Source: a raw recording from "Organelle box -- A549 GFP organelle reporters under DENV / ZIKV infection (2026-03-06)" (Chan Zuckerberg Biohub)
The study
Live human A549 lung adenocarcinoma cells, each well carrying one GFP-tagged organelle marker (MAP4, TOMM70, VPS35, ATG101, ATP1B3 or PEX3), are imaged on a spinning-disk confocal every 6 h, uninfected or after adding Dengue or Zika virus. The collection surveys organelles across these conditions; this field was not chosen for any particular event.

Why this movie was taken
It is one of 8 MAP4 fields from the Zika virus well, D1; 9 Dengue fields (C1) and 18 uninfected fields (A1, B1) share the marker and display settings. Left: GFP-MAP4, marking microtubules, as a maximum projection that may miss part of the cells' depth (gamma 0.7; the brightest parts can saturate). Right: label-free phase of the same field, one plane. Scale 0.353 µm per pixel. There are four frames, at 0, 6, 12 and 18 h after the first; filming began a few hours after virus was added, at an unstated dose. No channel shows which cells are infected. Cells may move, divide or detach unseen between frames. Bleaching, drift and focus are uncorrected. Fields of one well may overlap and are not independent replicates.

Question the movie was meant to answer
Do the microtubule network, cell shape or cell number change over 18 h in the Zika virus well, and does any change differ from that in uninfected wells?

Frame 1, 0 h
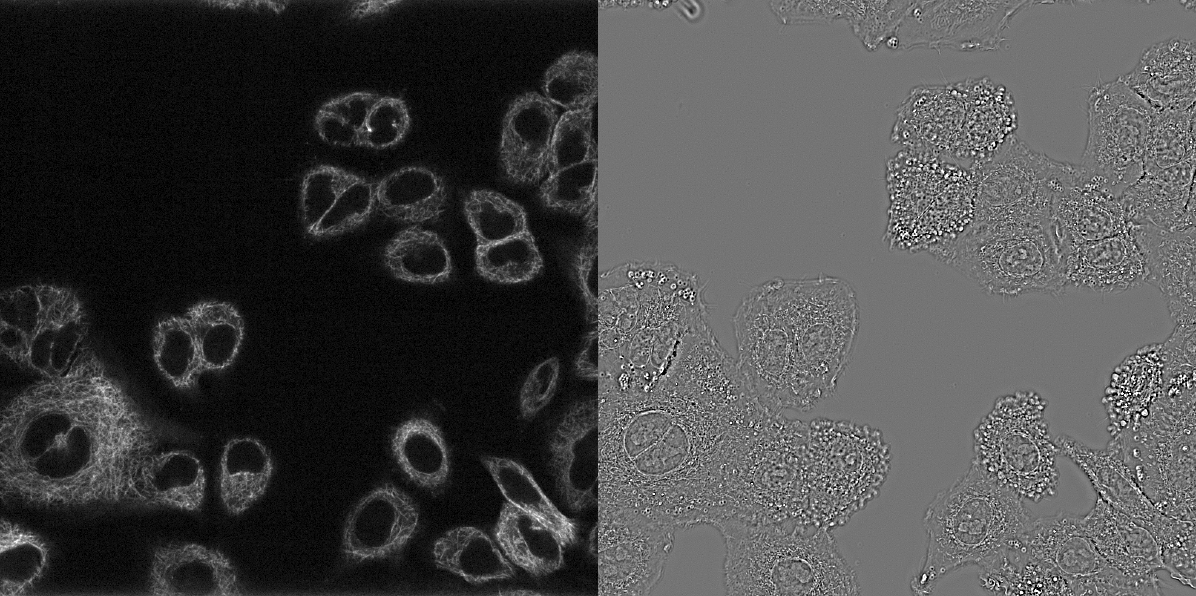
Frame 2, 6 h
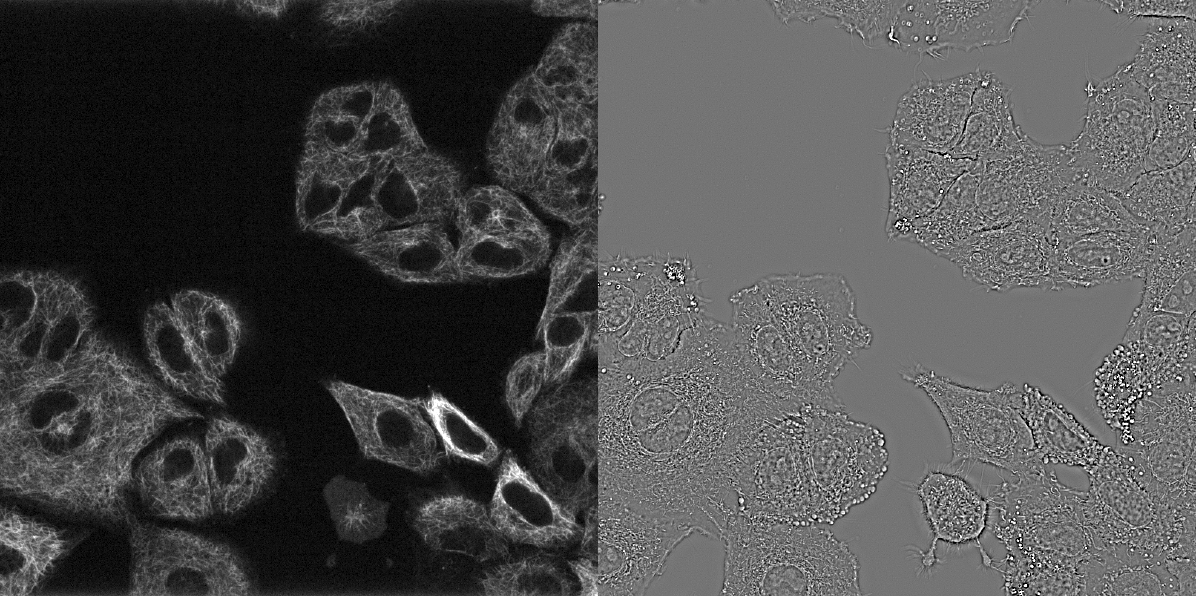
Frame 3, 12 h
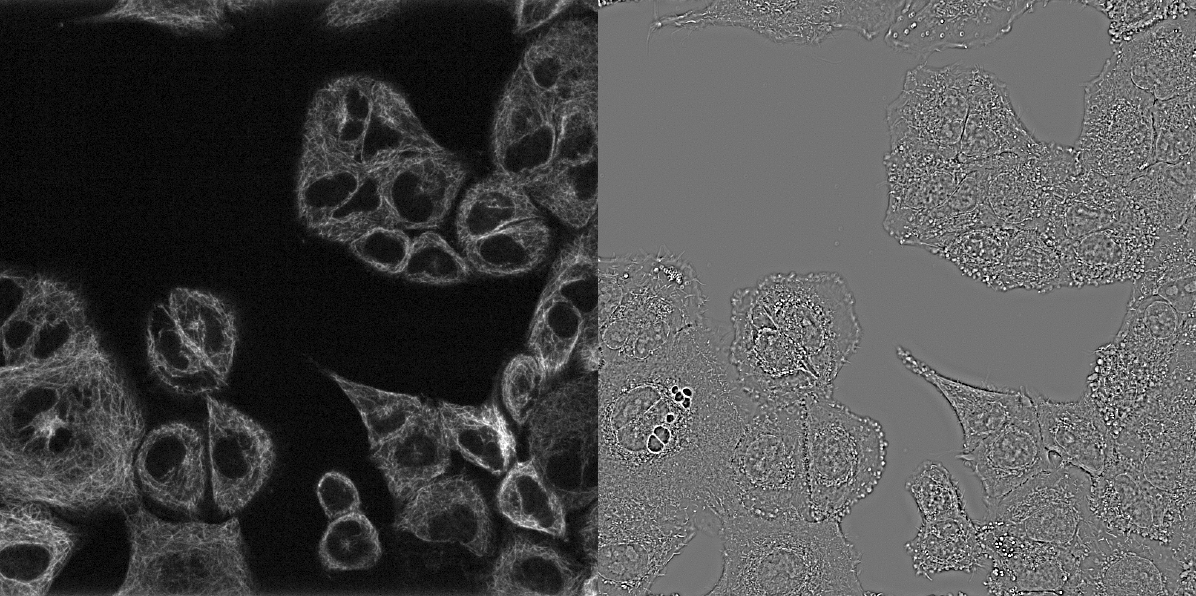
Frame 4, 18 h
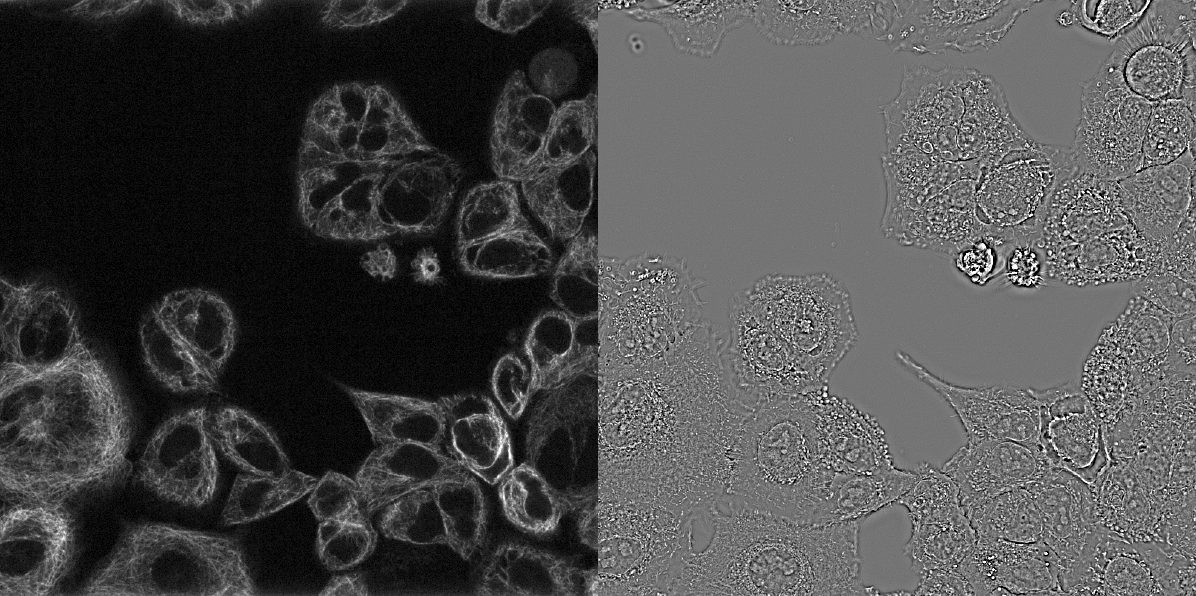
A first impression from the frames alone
Late cells with a MAP4 ring around a large round compartment and a sharp phase boundary: cage, contraction or cell-in-cell?. At 18 h both cells have a circular MAP4 rim around a large void and a newly sharp phase outline. In the angular-group cell, MAP4 filaments cross part of the ring's interior and a second MAP4-lined contour lies outside it, so the structure looks nested rather than like an ordinary interphase network around a nucleus. The upper-island ring is dimmer, and its round contour is already present at 12 h. Other work describes a microtubule cage enclosing the nucleus and Zika replication compartment, which could explain a MAP4 ring. A cage alone would not obviously produce a sharp phase edge, so a contracting cell, a giant vacuole or an engulfed cell remains possible. The notes report similar cells in two other fields of this well and none apparent in three uninfected fields at this hour. That is a well-level association from one infected well.

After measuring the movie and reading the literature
Zika-well cells: ringed core beside vacuole-like spaces
By the last frame, seven cells in two of three Zika fields, one in a Dengue field and none in two uninfected fields have a round, microtubule-ringed central body partly separated from the cell's rim by empty-looking spaces, which resembles two known Zika effects rather than one cell inside another.

What cannot be tested comes first: there is no marker for virus, ER, membrane or DNA, no z-stack, and only one Zika well. Infection, vacuole identity and cause are therefore inferences.

The structures themselves are real. At 18 h both named cells have a round MAP4-lined core, about 17 x 19 and 24 x 23 µm, with a phase edge absent at 12 h. In the angular cell a MAP4-poor space separates the core wall from a second, outer MAP4 wall.

In partly blinded scoring of shuffled tiles, a strict nested form occurred in 7 cells in the Zika well (2 in this movie, 5 in ZIKV_8, none in ZIKV_3), in 1 Dengue cell and in no cell of two uninfected fields. By automated void counts this is 7 of roughly 99 against 0 of roughly 78. Looser forms, with a sharp core edge or partial pocket, added 3 in ZIKV_8, 4 in ZIKV_3 and 1 in Dengue. The phenotype is thus uncommon, uneven between fields, and not unique to Zika. An edge measure agrees for Zika against control at 18 h, but misses the Dengue cell and fires on rounded and spindle cells.

The core is not an empty compartment. In 5 of 8 strict cells it holds a nucleus-sized dark lobe and a MAP4 meshwork lobe already visible at 12 h; in one ZIKV_8 cell they are also seen at 6 h. Together with the intact neighbours of the angular cell, this argues against cell-in-cell. Three cells do not help: one has a pocket at 12 h without a clear lobe, one could not be followed, and the Dengue cell has no distinct lobe at 12 h. The island cell is the weaker original case, since its lenses are thin, textured and could be clefts. The maximum projection could stack two cells into a nested contour, but single-plane phase shows the same walls.

I read this as one cell with a microtubule-wrapped perinuclear core and vacuole-like spaces around it. The first reader was right that a cage alone would not make the phase edge; the pockets supply it.

Both ingredients are published. In Zika-infected A549 cells a microtubule cage surrounds nucleus and replication vesicles by 24 h (PMC13288479). ER-derived vacuolization with paraptosis-like death is an established Zika effect (PMC7508361, PMC6971992; primary paper unavailable). No paper accompanies the record. What may remain new is only the geometry: pockets around a ringed core in live cells. Replicate wells with z-stacks and ER, DNA and double-stranded RNA markers would decide.

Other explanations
1. Cell-in-cell, about 8%. For: nested walls, surrounding space, round body. Against: lobes kept in place from 12 h in 5 of 8; no neighbour lost at the angular cell; no second crescent nucleus recognised in phase. Not excluded in ZIKV_8 (30,510), which could not be followed; no DNA stain.
2. Contraction or detachment leaving clefts outside the cell, about 15%. For: rounded core, thin textured island lenses, two shrunken rounded bodies below the island at 18 h. Against: outer MAP4 wall and retained margin in the angular cell.
3. Overlap of two cells in the GFP maximum projection, about 4%. It could by itself create a nested MAP4 contour. Against: the single-plane phase image shows matching walls and pockets in the same places.
4. Microtubule cage alone, about 2%. Against: it leaves the pockets and new phase edge unexplained.
5. Mitosis or focus/display artefact, about 1%. Mitotic cells show diffuse MAP4 and a spindle; neighbours keep normal texture; background SD is stable in the main movie.
6. For cause rather than structure: well-specific stress. Not excluded with one Zika well. The Dengue cells fit a flavivirus effect but also fit an occasional stressed cell.

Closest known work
Nearest: PMC13288479 (opened): A549 cells with Zika or West Nile virus; by 24 hpi an unacetylated microtubule cage surrounds clustered replication vesicles and the nucleus; cages in about 80% of Zika-infected cells. Same: cell line, virus, cage around nucleus plus compartment. Differs: fixed immunofluorescence; the passages returned describe no vacuoles or phase edge.
PMC8699624 (opened): SNB19 cells; toroidal Zika viroplasm beside a bean-shaped nucleus with a microtubule cage, mature in 79% at 24 hpi; Dengue slower. Differs: cell type, no outer pockets in the passages read.
PMC13517270 (opened): cage in 92% of Zika-infected SNB-19 cells; NS3 alone makes a similar structure.
PMC7508361 (opened): paraptosis-like vacuolization in Zika-infected myoblasts; cites Monel 2017.
PMC6971992 (opened): review of ER-derived vacuoles and paraptosis-like death in Zika infection.
PMC10754076 (opened): live imaging of Zika replication compartments whose movement did not need microtubules.
PMC5470047 (Monel 2017): attempted, unavailable. PMC11891074: abstract only.
Left as possibly new: the spatial relation of pockets to the ringed core, in live cells.

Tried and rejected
Long-phase-edge detector as a cell counter: rejected (misses the Dengue cell; fires on rounded, dead and spindle cells). MAP4 level and phase texture as proof of a fluid vacuole: failed, small contaminated boxes and textured lenses. My earlier unblinded counts (ZIKV_8 about 7, ZIKV_3 3-4) mixed strict and loose cases; replaced by the shuffled-tile scores. 'Two-lobed core precedes pockets in every cell': rejected, 5 of 8. All five permitted movies used; the other uninfected and Dengue fields were not seen.

